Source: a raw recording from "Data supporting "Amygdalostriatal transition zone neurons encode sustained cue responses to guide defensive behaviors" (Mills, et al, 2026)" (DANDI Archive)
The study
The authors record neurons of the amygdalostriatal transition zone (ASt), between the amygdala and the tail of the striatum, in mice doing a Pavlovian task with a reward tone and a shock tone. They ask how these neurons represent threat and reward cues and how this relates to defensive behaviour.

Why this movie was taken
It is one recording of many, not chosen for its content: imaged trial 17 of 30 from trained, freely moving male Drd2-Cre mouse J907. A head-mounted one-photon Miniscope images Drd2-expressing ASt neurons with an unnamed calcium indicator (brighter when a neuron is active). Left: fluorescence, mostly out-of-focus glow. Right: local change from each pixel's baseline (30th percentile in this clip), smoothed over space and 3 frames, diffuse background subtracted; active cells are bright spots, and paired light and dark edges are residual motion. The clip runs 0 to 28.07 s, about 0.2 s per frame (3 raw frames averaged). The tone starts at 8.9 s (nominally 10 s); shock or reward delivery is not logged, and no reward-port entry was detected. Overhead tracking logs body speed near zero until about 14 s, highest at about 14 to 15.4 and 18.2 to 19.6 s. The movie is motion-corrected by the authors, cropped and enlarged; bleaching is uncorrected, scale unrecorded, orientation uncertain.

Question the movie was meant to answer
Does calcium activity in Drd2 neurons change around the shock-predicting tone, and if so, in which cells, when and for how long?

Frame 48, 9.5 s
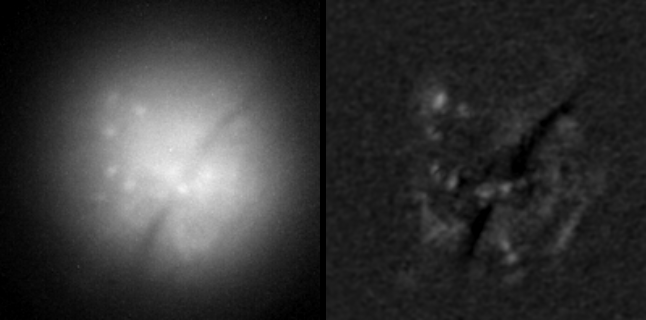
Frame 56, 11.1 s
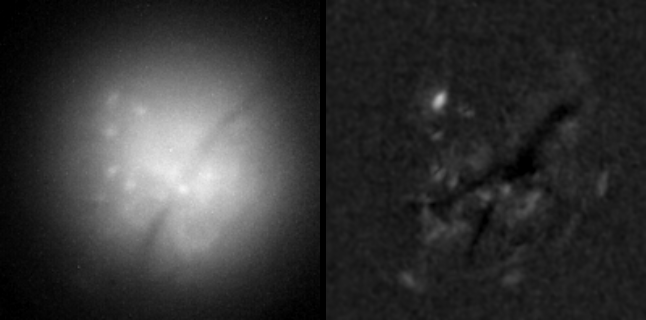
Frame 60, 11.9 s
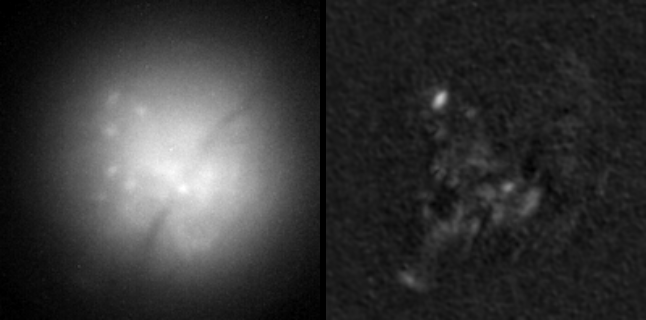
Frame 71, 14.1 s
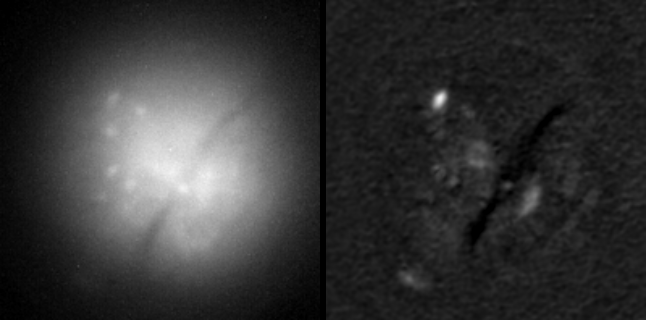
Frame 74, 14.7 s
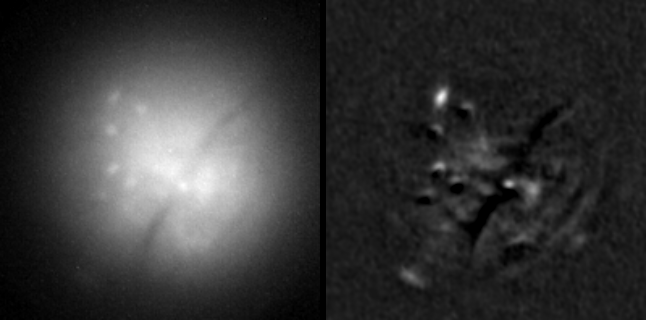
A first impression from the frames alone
One neuron switches on within about half a second of the tone and stays raised for at least 19 s, through stillness and running. Seen: faint before the tone, this neuron rises from about 9.1 s, reaches a plateau by about 10.1 s, climbs further while the mouse is still, peaks near the nominal tone end and keeps about half its gain at 28 s. The late neuron loses half its signal in about 3 s and the travelling pre-tone source in about 1 s, so a fixed slow indicator decay does not easily explain it. Neighbouring cells do not share the rise, which argues against a general focus or tissue shift. Known: spiny projection neurons usually need continuing convergent input to keep firing. Inference: the cell could carry a lasting threat or expectation state, integrate its input, or clear calcium unusually slowly. The rise through the tone and the decline after it make a cue-maintained state worth testing, but this is a single trial.

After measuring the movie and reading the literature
One neuron stays bright through a warning tone
In one trial, one nerve cell out of about 20 bright spots in a mouse's amygdala-striatum border zone lit up as a shock-warning tone began and stayed bright past its end, a long tone response of a kind the authors already report, though a single trial cannot exclude coincidence.

The main limits come first. This is one cell among 20 measured regions on one trial. Its other shock trials were not available, shock delivery is not logged, and its own calcium clearance could not be measured. Only 8 rapid rises were detected in this movie and 1 fell in the tone window, against 0.29 expected by rate, so coincidence is a live rival.

The observation itself holds. The cell is dim for 8.9 s, starts rising in the frame of tone onset, is half-way to its plateau 0.4 s later, climbs further, and keeps about half its peak gain at 28 s. The field moves by up to about 2 px and gives fixed neighbouring regions a small false step, but shifting the pre-tone image cannot reproduce the rise, and aligned neighbours stay within about 10%. There is no splice, repeated frame or clipping in the panel used. Averaging three raw frames limits timing to about 0.2 s.

Two details change the story. The signal steps up again at 18.6-19.6 s, where the shock should fall: the paper says it co-terminates with the tone and excites many of the same cells. The mouse was also running, so the cause is untested. And decay is slow here: time constants are 3.4-4.4 s and 5.3 s in two other cells and 10.4 s in the target. Even with 10.4 s, input is needed during the tone, as steady firing or bursts, but none is needed after about 20 s. A state outlasting the cue is not shown.

Other movies give mixed support. Tone-window onsets number 2 of 5 events in trained J650, 0 of 1 in trained J642, 2 of 20 in the unpaired control and 1 of 27 with a reward tone. Long events occur in the unpaired mouse too, and in the target's neighbour without any tone, while the matched target stays silent for a minute. Long events are therefore not a mark of learned threat, and threat coding by this cell is untested.

The nearest paper is the source: Drd2 neurons respond to the shock tone over 0-1 s and 1-10 s, more than in unpaired controls, with sustained clusters. Its Methods say the post-cue window was extended to 10 s to confirm return to baseline. All that is left as new is that one cell, on one trial, had not returned by about 9 s. Real, mostly ordinary for this study.

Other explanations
1. Chance: a spontaneous long event that happened to start at the tone (about 25%). For: 1 of 8 events in the tone window against 0.29 expected, with the cell chosen afterwards; neighbour c2 has long events with no tone; unpaired J917 has long events off tone. Against: quiet for 8.9 s here and 60 s in another session.
2. Sensory, startle or arousal response rather than learned threat (about 30% as the main driver; overlaps the favoured account). For: the unpaired mouse also has 2 tone-window onsets; brief brightening around the cell at frames 45-47; vessel darkening and field shift within about 1 s. Against: the paper finds larger responses in paired mice; body speed near zero until about 14 s.
3. Motion or focus (under 5%). Against: shift test and aligned neighbours. The fitted centre moves a few px, somewhat more than neighbours, so part of the dim pre-tone glow might be another source.
4. Separate bursts near 9, 13, 17 and 19 s rather than steady firing (about 50% as the form of input). For: bumps in the trace, and only 0.15 at 14-16 s with tau 10.4 s. Not separable without spikes.
5. Persistent state outlasting the cue (about 10%). For: tau 10.4 s against 3.4-5.3 s in two other cells. Against: slow clearance or a shock-evoked burst explains it.

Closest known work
Nearest: PMC13592531 (source; opened). Same region, cell type, task, and sustained shock-tone response; differs in being averaged over trials and in stating return to baseline by 10 s after the cue. Left as new: only that one cell on one trial had not returned by about 9 s.
PMC9897731 (opened, selected passages): ventral tail striatum D1 and Adora (indirect-pathway) imaging in fear learning; indirect-pathway cells respond to shocks and movement onset, and it is D1 cells that gain tone responses.
PMC12139847 (opened, selected passages): fibre photometry in tail striatum; indirect-pathway signal lasts through a safety tone; bulk signal, different learning.
PMC10636191 (opened, selected passages): auditory striatum tone responses grow with fear conditioning; D1 and D2 not separated.
PMC7884702 (abstract only): D2 tail-striatum pathway and sustained cortical responses in looming-sound defence.

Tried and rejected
Motion, by shifting the pre-tone image, best-aligned ROIs and a moving Gaussian fit: rejected as the cause. Clipping: right panel only; left panel used. Splice or repeated frames: none. Averaging: 3 raw frames per frame limits timing to about 0.2 s but cannot make an 18 s event; the right panel's 3-frame smoothing and 30th-percentile baseline are avoided by measuring the left. Excerpting: the clip start hides earlier activity, the end cuts off the return, and one trial of 30 hides repeatability. Bleaching: global mean falls about 3%, the wrong direction for a rise. Single burst with slow decay: rejected for the tone, not for the time after. Chance: not rejected. Target's own clearance rate: not measurable; the same 60 s traces do find events in its neighbours. Cell identity between J907 movies rests on the constellation of cells and vessel, not formal registration. Event counts in other movies use fixed ROIs without motion tracking.

